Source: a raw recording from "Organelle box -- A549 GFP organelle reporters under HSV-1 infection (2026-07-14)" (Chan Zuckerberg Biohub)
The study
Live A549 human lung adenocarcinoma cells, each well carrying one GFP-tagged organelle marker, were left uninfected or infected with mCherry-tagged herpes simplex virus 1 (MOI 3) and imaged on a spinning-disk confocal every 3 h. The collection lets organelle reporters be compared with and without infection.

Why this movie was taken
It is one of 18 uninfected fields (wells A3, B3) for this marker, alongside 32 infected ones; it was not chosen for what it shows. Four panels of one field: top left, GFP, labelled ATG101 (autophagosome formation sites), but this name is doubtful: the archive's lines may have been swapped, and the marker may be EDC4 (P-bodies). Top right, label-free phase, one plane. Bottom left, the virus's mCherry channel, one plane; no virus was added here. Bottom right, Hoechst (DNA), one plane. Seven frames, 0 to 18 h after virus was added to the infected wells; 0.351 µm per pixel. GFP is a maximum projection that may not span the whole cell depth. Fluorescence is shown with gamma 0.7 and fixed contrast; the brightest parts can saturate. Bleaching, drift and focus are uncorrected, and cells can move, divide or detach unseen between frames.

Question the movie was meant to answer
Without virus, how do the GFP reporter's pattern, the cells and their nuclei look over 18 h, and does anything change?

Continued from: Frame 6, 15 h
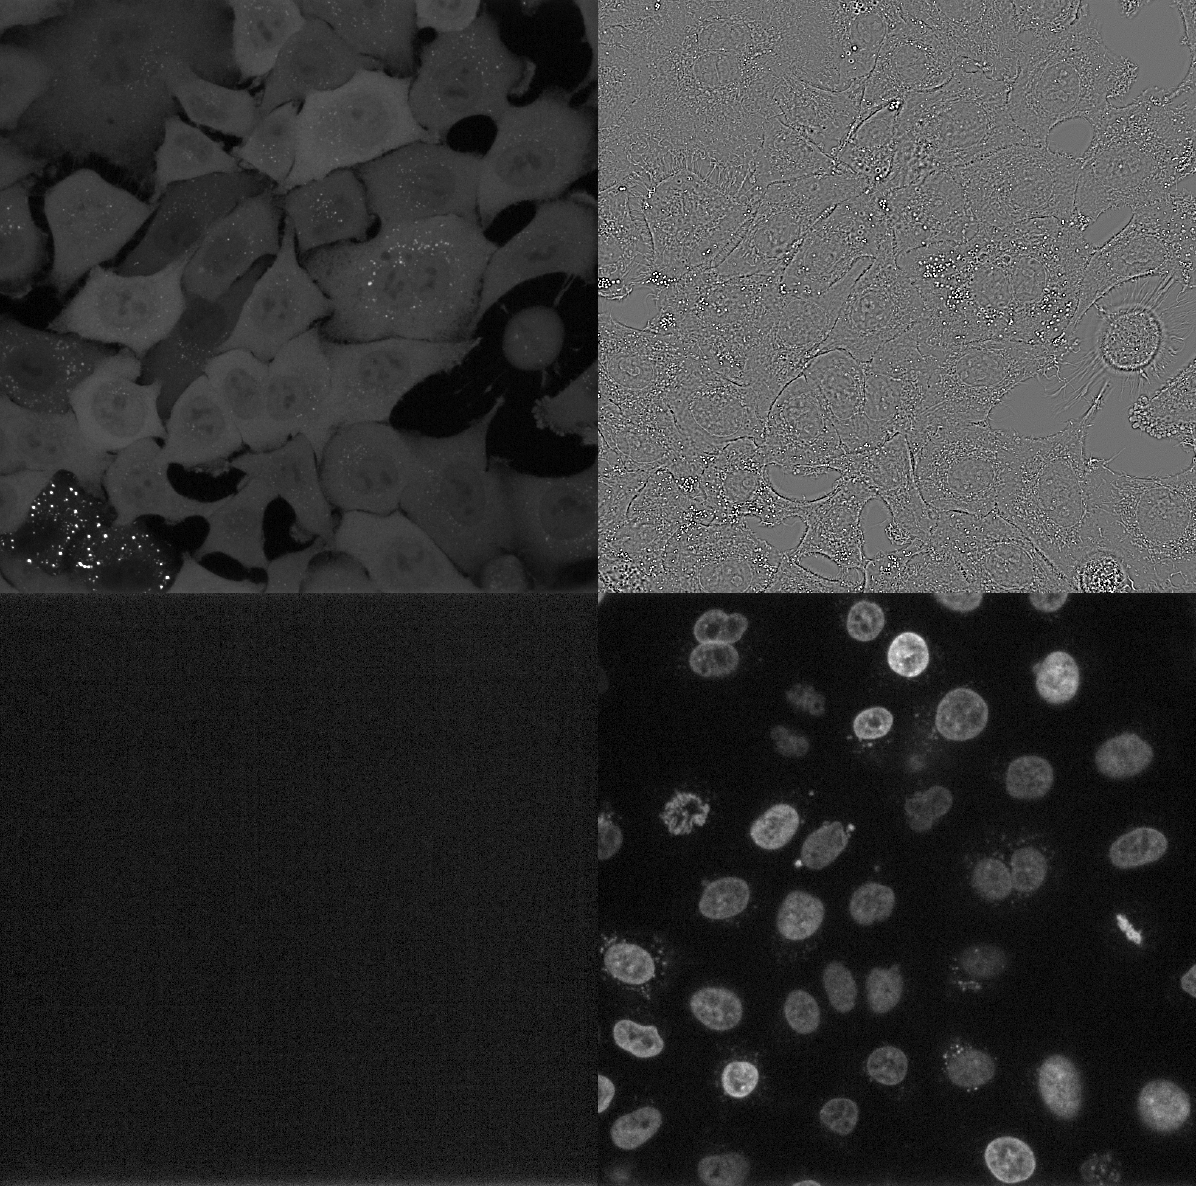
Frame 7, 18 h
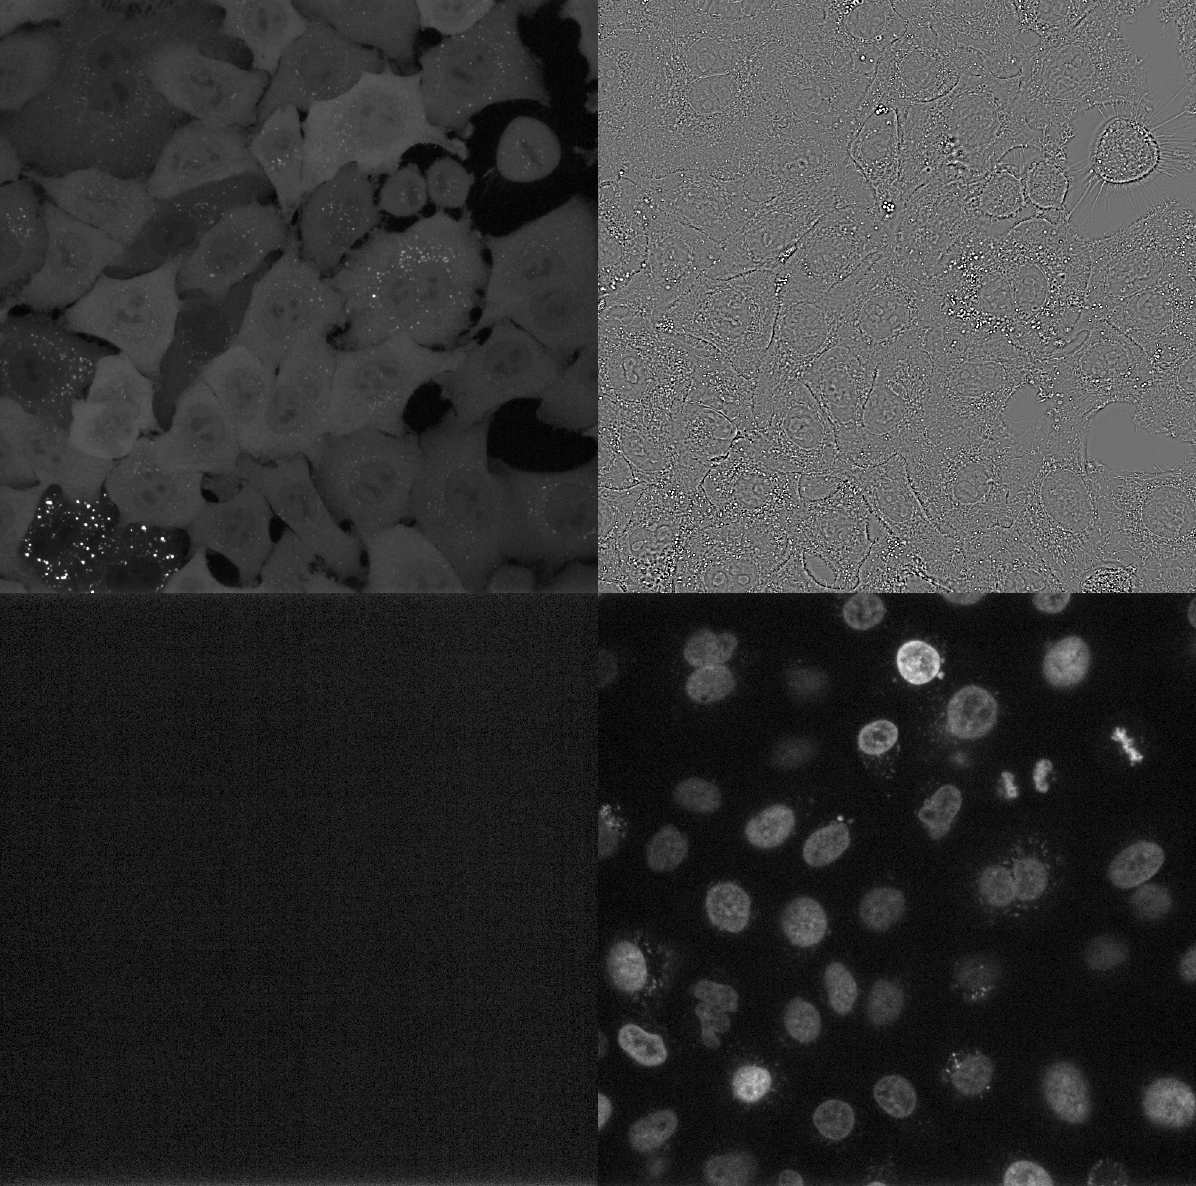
All three divisions under way at 15 h have moved on. The metaphase cell on the right and the prometaphase cell on the left have each been replaced by two decondensed nuclei in spread cells, and the small upper-left daughters now have smoother nuclei. Respreading has closed much of the gap around the former metaphase cell.

Two other cells have entered mitosis: one is rounded at metaphase with retraction fibres, while its neighbour has reached late anaphase or telophase, with separated chromatin masses in two nearly divided lobes. Both keep small puncta, about nine in the metaphase cell, so puncta are not reliably lost in mitosis here.

Not every nucleus is normal. An oval nucleus on the left has become a chain of lobes inside one compact cell. Slippage is unlikely, because this nucleus was in interphase 3 h ago and drug-arrested A549 cells take about 19 h on average to slip [PMC3006339]. Deformation is plausible, since apparently the same nucleus was two-lobed at 3 h and later rounded up; a failed division or overlapping nuclei are alternatives.

Puncta are slightly clearer in many cells as several nuclei blur, and both large-foci cells persist. Over 18 h the uninfected cells kept dividing. Bright puncta fell about twelvefold in density by 3 h and then stayed between one tenth and one third of the starting level, a lasting drop on which smaller, partly focus-linked changes were superimposed; mCherry stayed at background.

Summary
These uninfected A549 cells kept growing, migrating and dividing asynchronously for 18 h. Their GFP-tagged protein sat in a diffuse pool and small puncta, either P-bodies or autophagosome formation sites, since the tag's name is doubtful.

A cell in metaphase at 0 h had divided by 3 h. Another, in metaphase at 9 h, had divided by 12 h, together with a neighbour. Three more were in or just past mitosis at 15 h, and two others at 18 h, one in metaphase and one in late anaphase or telophase. Rounded cells held on by retraction fibres. Their GFP was mostly diffuse, but every mitotic cell examined kept a few small puncta.

Bright interphase puncta were about twelve times denser at 0 h than at 3 h and recovered to at most a third. The diffuse pool dimmed until 6 h, then returned to its starting level by 9 h. The large binucleate cell kept its puncta without dividing. One corpse, already present at 0 h, broke up. Countable nuclei rose from about 33 to 47, and cells came to cover over 90% of the field, from about 60%.

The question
The movie answers this partly. Cell behaviour is clear: without virus the monolayer fills in, mitoses are caught at 0, 9, 15 and 18 h, most interphase nuclei stay intact, death is rare and mCherry stays at background.

The reporter baseline does change. Puncta are abundant at the start and sparser afterwards, and three other uninfected fields from both wells show the same early fall, by 45–80%. Infected cells should therefore be compared with time-matched controls. Focus contributes, but nuclei equally blurred at 0 and 6 h go with very different puncta density, and recovery of the diffuse pool means bleaching alone is not enough. Relief from handling stress is a guess. A shallow projection could still miss puncta, and the marker's identity remains unresolved.

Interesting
1. The large-foci cell probably divided between 6 and 9 h. One nucleus became two smaller ones, and bright foci then occupied two adjoining territories through 18 h. In another uninfected field of the same well, a cell of this kind also gave two foci-bearing cells between 12 and 15 h. Such cells have an unusually dim cytosol, so their protein seems to partition into foci rather than simply being overexpressed. The state may be inherited, or the foci may survive mitosis. Confidence is moderate, because no mitosis was seen in either. Imaging every 5 min, with EDC4 and ATG101 antibodies, would test this.

2. Nuclear lobes come and go. The two lobed nuclei at 0 h became smoother by 15–18 h, while a nucleus that was oval at 15 h, and apparently two-lobed at 3 h, became lobed by 18 h. Reversible deformation fits; aberrant division could also produce lobes that later merge or reshape. Confidence is moderate for the shape change and low for its cause. Histone and lamin reporters imaged frequently would test it.

3. Diffuse GFP seems to enter nuclei but avoid nucleolus-like patches, clearest at 15 h. Small ATG101 might enter more readily than large EDC4, but overlying cytoplasm, cleaved GFP or autofluorescence could mislead. Confidence is low. Single-plane stacks, untagged cells and a GFP blot would test it.

